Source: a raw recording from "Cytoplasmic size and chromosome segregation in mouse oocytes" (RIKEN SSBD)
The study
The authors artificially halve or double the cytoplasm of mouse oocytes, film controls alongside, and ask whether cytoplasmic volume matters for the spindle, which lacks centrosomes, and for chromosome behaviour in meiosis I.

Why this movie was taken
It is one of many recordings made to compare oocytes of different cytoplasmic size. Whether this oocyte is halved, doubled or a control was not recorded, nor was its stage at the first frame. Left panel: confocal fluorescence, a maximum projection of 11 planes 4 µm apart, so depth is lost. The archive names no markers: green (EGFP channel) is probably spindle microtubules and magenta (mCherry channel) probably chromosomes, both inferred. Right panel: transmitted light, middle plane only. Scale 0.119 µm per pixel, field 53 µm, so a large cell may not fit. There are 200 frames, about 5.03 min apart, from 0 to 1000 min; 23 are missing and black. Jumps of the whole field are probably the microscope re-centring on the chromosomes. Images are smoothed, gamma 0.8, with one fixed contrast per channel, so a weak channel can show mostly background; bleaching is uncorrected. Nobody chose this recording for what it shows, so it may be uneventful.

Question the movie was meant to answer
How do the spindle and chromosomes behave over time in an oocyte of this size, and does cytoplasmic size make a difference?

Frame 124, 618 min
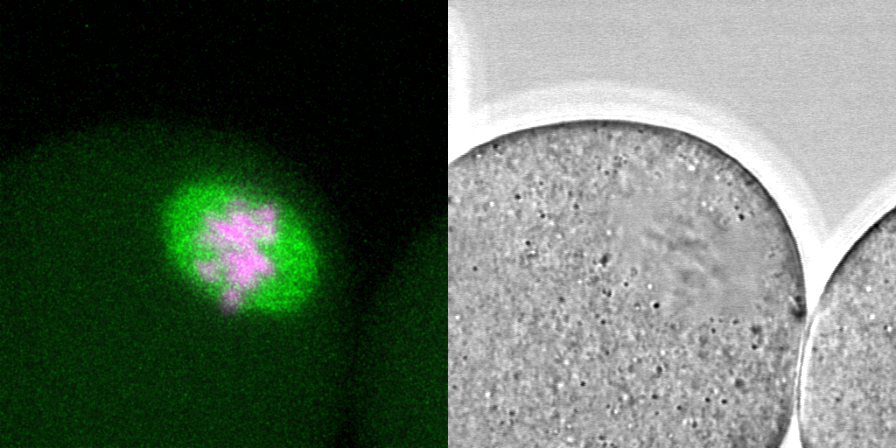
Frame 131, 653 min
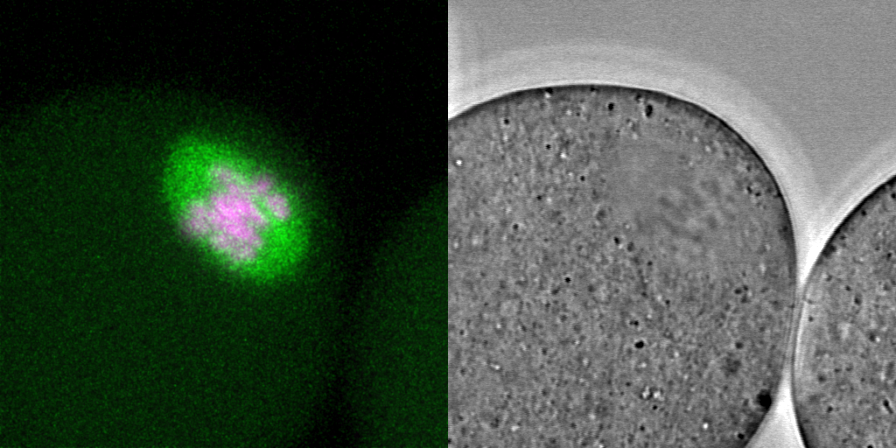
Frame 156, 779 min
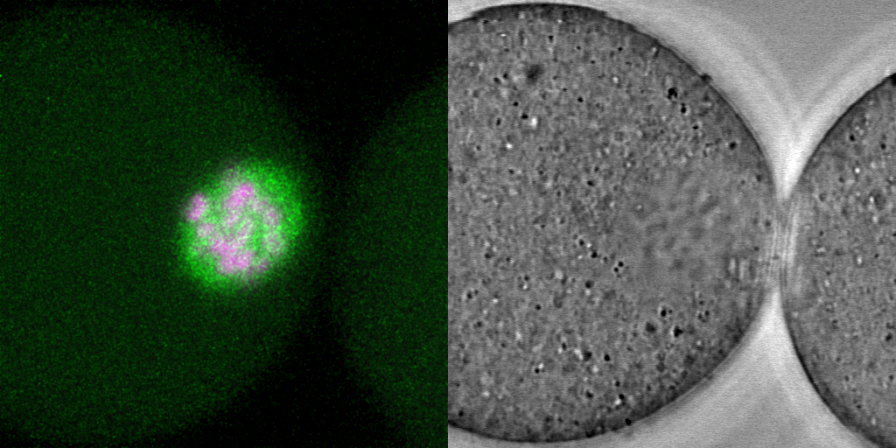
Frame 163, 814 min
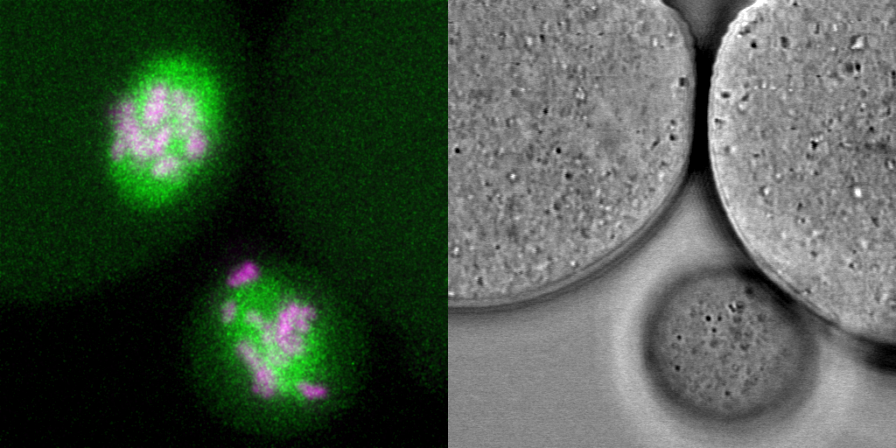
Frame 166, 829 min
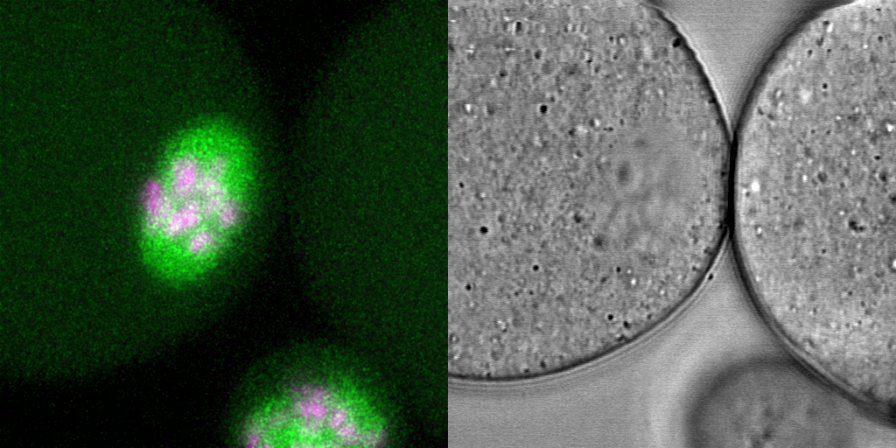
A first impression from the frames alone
The spindle seems to turn about one preferred axis, the line from cell centre to nearest cortex. The spindle alternates between side views lying parallel to the nearest cortex (about 618–744 and 829–854 min) and near end-on views (749–799 and 899–915 min). Through this it keeps roughly the same depth below the cortex and stays on the same side of the cell. Rolling about an arbitrary axis would carry an eccentric spindle around the cell. Rotation about the radial axis would swap side and end-on views in place while keeping the spindle parallel to the cortex, as seen. This is an inference from projections. It could mean weakly anchored spindle swivelling, or the whole oocyte pivoting about its contact with the neighbour.

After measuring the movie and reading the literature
Spindle seems to swivel under the egg's surface
In this one mouse egg the chromosome-separating spindle appears to turn roughly flat beneath the cell surface, at about 10 µm depth, showing alternately its side and its end, but flat projected images cannot say whether the spindle or the whole cell turned.

The two tests that would settle this could not be run. The individual planes are not available, so the spindle's axis was never measured in 3D; and the granules lose their pattern between frames five minutes apart, so whole-cell rotation was not tested.

Seen, in one oocyte. A spindle lying about 10 µm beneath the cell surface changes twice from long to round in outline: 20.1 µm at f118-149, 15.2 at f156-160, 21.4 at f167-171 and 15.6 at f176-185, with width 11-13 µm. The order survives changes of threshold. Each time it rounds, the chromosomes resolve into about twice as many spots, as expected when looking down the spindle. When elongated it lies within 10° of parallel to the nearest surface in 34 of 44 frames.

Inferred. Reading rounding as tilt, the spindle stays within about 30° of the tangent plane while its compass direction changes. A spindle held parallel has only that rotation left, so the 'preferred axis' largely restates that it is held parallel.

Against. At f156-160 the residual axis is only 52-55° from radial. The chromosome spread ratio does not return to 0.80 in the second side view but stays at 0.97, and length x width² falls from 1723 to about 1250-1390 µm³. Some real shortening or rearrangement may therefore be mixed in; this oocyte's spindle was truly short earlier (f56-86), though with chromosomes still banded. A free rotational walk gives as low a radial component in 1-3% of runs at the step estimated from the data, and in 7-18% at slower steps.

Not confirmed. The spindle does not stay on one side: its direction sweeps from +41° to -41°, crossing the neighbour contact near f160-164. Spindle alone or whole cell: about even.

Projection matters. Maximum projection discards depth, so rotation out of the plane and shortening look alike, tilt sign is lost and the radial direction is in-plane only. Projection could turn shortening into an apparent swivel; the chromosome spots are the main evidence that it did not.

Other movies. One of three (3_19_L10) shows the turn; L8 is unclear; 4_2_L10 does not show it.

Literature. The source paper's text was not found; its abstract is silent. The nearest opened paper, PMC8448345, establishes parallel placement and reports peripheral spinning in 10/35 drug-treated activated eggs. What may be left as new is repeated swivelling without activation, in two of four movies, cause untested.

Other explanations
1) Whole-cell rotation with a component about the radial line (about 50% as the mover; compatible with the geometry). For: cells jostle and the spindle direction drifts >80° in the field. The granule test was silent: correlation 0.08-0.14, scattered best angles, although a synthetic 5° turn was recovered. A pivot fixed at the neighbour contact is disfavoured, since the spindle passes the contact.
2) Real shortening and re-elongation, alone or mixed with tilt (about 20%). For: length x width² falls; the chromosome ratio stays near 1 in f167-171; this oocyte truly has a shorter spindle at f56-86 (about 17 µm). Against: in f56-86 chromosomes stay banded (0.62-0.71; 7-10 blobs) unlike the later round phases (0.98-1.13; about 13). Partial spindle disassembly is not excluded.
3) Free tumbling (about 8%): 1-3% of simulated walks at the estimated step, 7-18% at slower steps.
4) Segmentation, re-centring or bleaching artefact (<3%): order robust to threshold, visible by eye.

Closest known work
Nearest, opened: PMC8448345 (passages). Metaphase II mouse spindles are actively kept off-centre and parallel to the cortex; the rotation studied tips the spindle perpendicular in anaphase II; with Bi-2536, 10/35 spindles in activated eggs 'engaged in a spin around the cell periphery'. Same: parallel placement, and motion around the periphery. Differs: activated, drug-treated anaphase II. Left as possibly new: repeated side-to-end swivelling without activation, in 2 of 4 movies. Opened in passages: PMC6063951, which measures only spindles whose long axis lies in the image plane, so this turn would be excluded. Not opened: PMC6959240 and PMC8077531, on actin-based spindle migration and positioning.

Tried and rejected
Transmitted-light outline fits failed and were discarded; fluorescence outline used, which lies slightly inside the true edge. Granule rotation: no usable signal. Length x width²: goes slightly against pure rotation. Chromosome spread ratio as a tilt measure: works for the first swing, not the second side view. First null simulation was replaced by one with a step estimated from the data. One script crashed.

